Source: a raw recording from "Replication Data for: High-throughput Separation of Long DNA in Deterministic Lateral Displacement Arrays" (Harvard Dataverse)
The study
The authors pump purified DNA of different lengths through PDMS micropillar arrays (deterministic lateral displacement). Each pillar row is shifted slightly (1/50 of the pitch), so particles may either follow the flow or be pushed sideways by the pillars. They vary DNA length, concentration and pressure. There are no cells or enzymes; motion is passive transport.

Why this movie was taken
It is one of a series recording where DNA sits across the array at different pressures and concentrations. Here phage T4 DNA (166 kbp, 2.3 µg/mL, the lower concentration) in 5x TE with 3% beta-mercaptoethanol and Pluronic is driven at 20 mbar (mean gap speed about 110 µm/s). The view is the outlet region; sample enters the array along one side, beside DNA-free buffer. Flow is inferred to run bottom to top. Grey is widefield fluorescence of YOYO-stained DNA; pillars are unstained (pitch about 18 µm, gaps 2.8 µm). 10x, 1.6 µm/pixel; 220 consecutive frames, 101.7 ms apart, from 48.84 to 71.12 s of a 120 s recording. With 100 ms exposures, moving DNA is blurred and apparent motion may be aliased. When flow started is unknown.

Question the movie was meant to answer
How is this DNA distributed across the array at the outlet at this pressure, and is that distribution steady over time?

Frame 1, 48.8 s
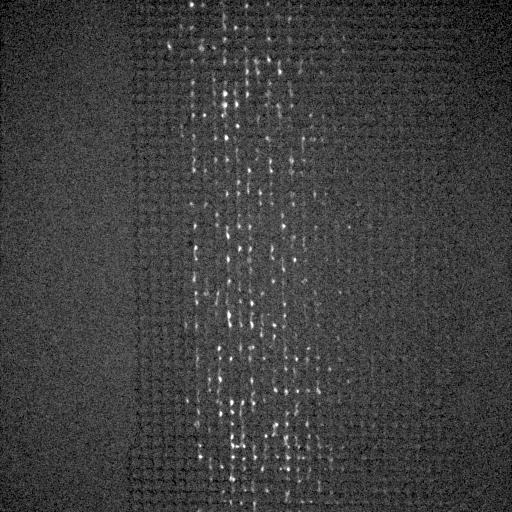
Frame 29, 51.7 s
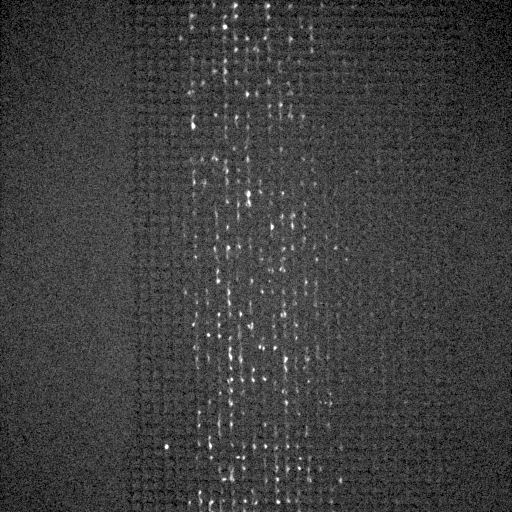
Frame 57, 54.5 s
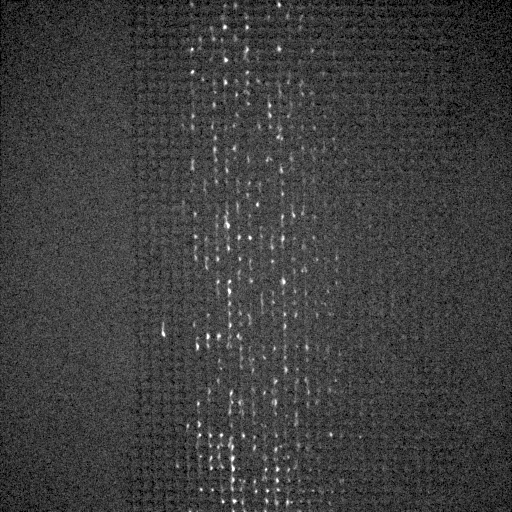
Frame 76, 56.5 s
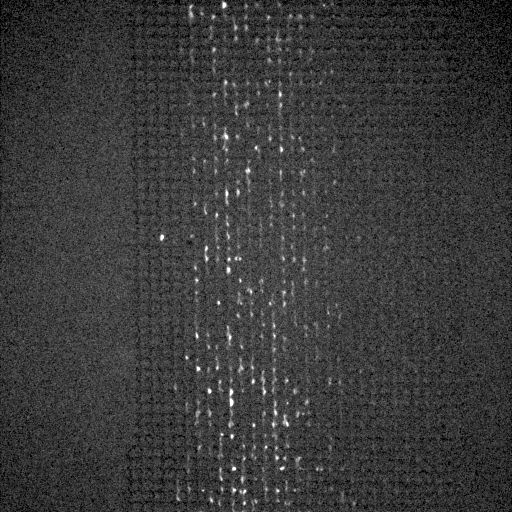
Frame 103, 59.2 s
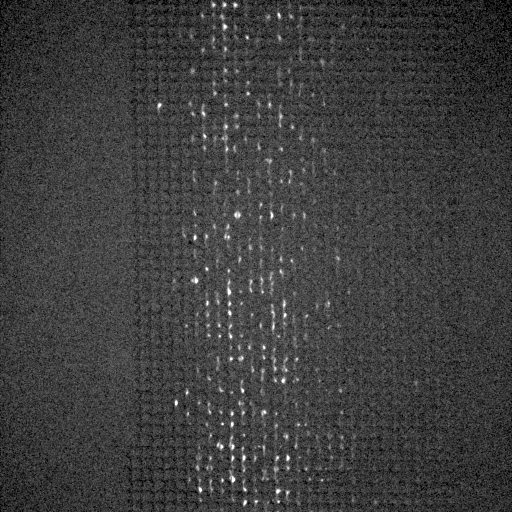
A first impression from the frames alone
Slow lane crossings cluster near a boundary step and run almost entirely away from the near edge. Seen: some coils leave their lane, pause about a second between two successive pillars, then continue in the next lane. My notes count about 90 of these, essentially all in the direction opposite to bumping and concentrated in the upstream rows, while most followed coils downstream hold their lane. Established: in such arrays a flow-following particle crosses about once per 50 rows, and array boundaries can disturb flow. Inference: crossings should be spread over all rows if they came only from the bulk design. Clustering suggests a local sideways flow at the boundary step, or a shared phase of the row shift, that makes partly bumped DNA slip at particular rows. If real, displacement is lost at a few repeated places and not gradually.

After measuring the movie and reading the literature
DNA slips sideways mainly near a wall step
Long DNA steered sideways by tiny pillars lost its lane mostly in the rows around a step in the array's side wall (42 of 62 clear slips in 8 of 46 rows), perhaps because the step makes fluid leak sideways, though the flow itself was not measured.

What speaks against a general claim comes first. One wall step is in view, flow was not measured, and a simple flow model gets the location but not the shape of the effect.

In these pillar arrays a large particle is bumped along its tilted lane, while a small one slips back one lane about every 50 rows. By bulk design slips should be spread evenly along the array. For T4 DNA at 20 mbar they are not. I fitted the pillar lattice and made kymographs along the slow space between successive pillars. Slips appear as bright diagonal tracks, a coil creeping from one lane to the next. With strict criteria 62 go away from the near edge and 7 the other way; 42 of the 62 lie in the 8 most upstream of 46 rows. The upstream share stays at 61-70% over eight detector settings; the direction ratio falls to 95:54 in the loosest, where lane glare leaks in. DNA traffic is flat, and synthetic slips are recovered about equally at all heights, so brightness and focus do not produce it. Per row passed the rate is about 2.4% there and 0.19% mid-view.

The 50 mbar movie of the same step repeats it: 127 against 7 in the same lanes, and 92 of 1302 row passages upstream against 12 of 6645 mid-view. This is a second speed, not a second step.

The walls run parallel to the lanes, then at one height cut off a lane on the left and add one on the right. Fluid must then cross lanes mainly around that height. A resistor network of this layout predicts such a concentration without fitting and beats a uniform profile in all 12 lane groups tested. But the observed cluster is sharper than predicted, slips at the top are fewer except in the leftmost lanes, and in far-right lanes at 50 mbar 60% occur in the 8 rows just downstream instead of at the step. At 500 and 1000 mbar bridging bands lie away from the step. A shared phase or memory of the row shift is therefore a serious rival, alone or with the step. The neighbouring step or a full flow simulation would decide.

The movies are consecutive excerpts in projection at 10x. Blur and the 0.1 s exposure can hide fast slips, so counts are lower bounds, but they would hide them alike in all rows. The excerpt shows less than one period, so periodicity is unseen.

The source paper plots lateral distributions and does not mention this in the text read. That walls disturb bumping is known (PMC11506467; PMC13118485). What remains is a counted, row-by-row case for single DNA molecules deep in the array.

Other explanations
1. Shared phase or memory of the row shift: coils slip together about every 50 rows. For: oblique slip zone, delayed about 8-10 rows in far lanes; oblique bands away from the step at 500/1000 mbar. Against: rows of an infinite shifted array are equivalent, so something must set the phase (the step or the inlet could); the same rows are used at 20 and 50 mbar. About 0.32, and it may act together with the step.
2. Detection or focus artefact. Against: flat injection recovery and traffic, stable over 8 settings. About 0.02.
3. Local defect near those rows. Against: many lanes and several rows are involved; the debris at (190,241) is elsewhere. Not excluded outside the view. About 0.06.
4. Device-wide or outlet-related sideways flow. Against: very few slips mid-view. About 0.05.
5. Uniform bulk zigzag or diffusion: rejected as the main account at 20 and 50 mbar by the row profile.

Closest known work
Nearest opened: PMC11506467 (passages), a numerical and experimental study of boundary correction in such arrays. It says uncorrected walls disturb streamlines and shift the critical diameter near the edge, costing about 5% efficiency. Same: wall-induced loss of bumping. Differs: cells, near-wall, no row-resolved slips of single particles.
PMC13118485 (passages): says wall effects can be significant in narrow devices and can be compensated by wall design, citing Pariset 2017 and Inglis 2009; also cites Kim 2017 and Vernekar 2017 on anisotropic permeability. Those four were not opened and may contain the flow pattern.
PMC9611613 (opened): same movies, no row-resolved slips.
Left as new: counted slips of single DNA molecules, by row, about 5 to 25 lanes from the near wall around one step. Searches covered only open papers' titles and abstracts.

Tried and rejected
Loose event detectors counted lane glare and gave 855-974 mostly false events; replaced by strict track shape plus injection tests. Per-movie lattice refits gave false V-shaped bridging maps; replaced by the main lattice with a measured shift. A bridging-variance hump at y 100-200 is lane halo, since it holds almost no clean tracks; the same halo makes the 50 mbar variance map unreliable, so tracks were used there. Tracking at 500 and 1000 mbar was not attempted because of blur. The high-concentration movie was not used as a control. My earlier statement that the model's zone shape matches the widening at 50 mbar did not survive a check for the far-right lanes.

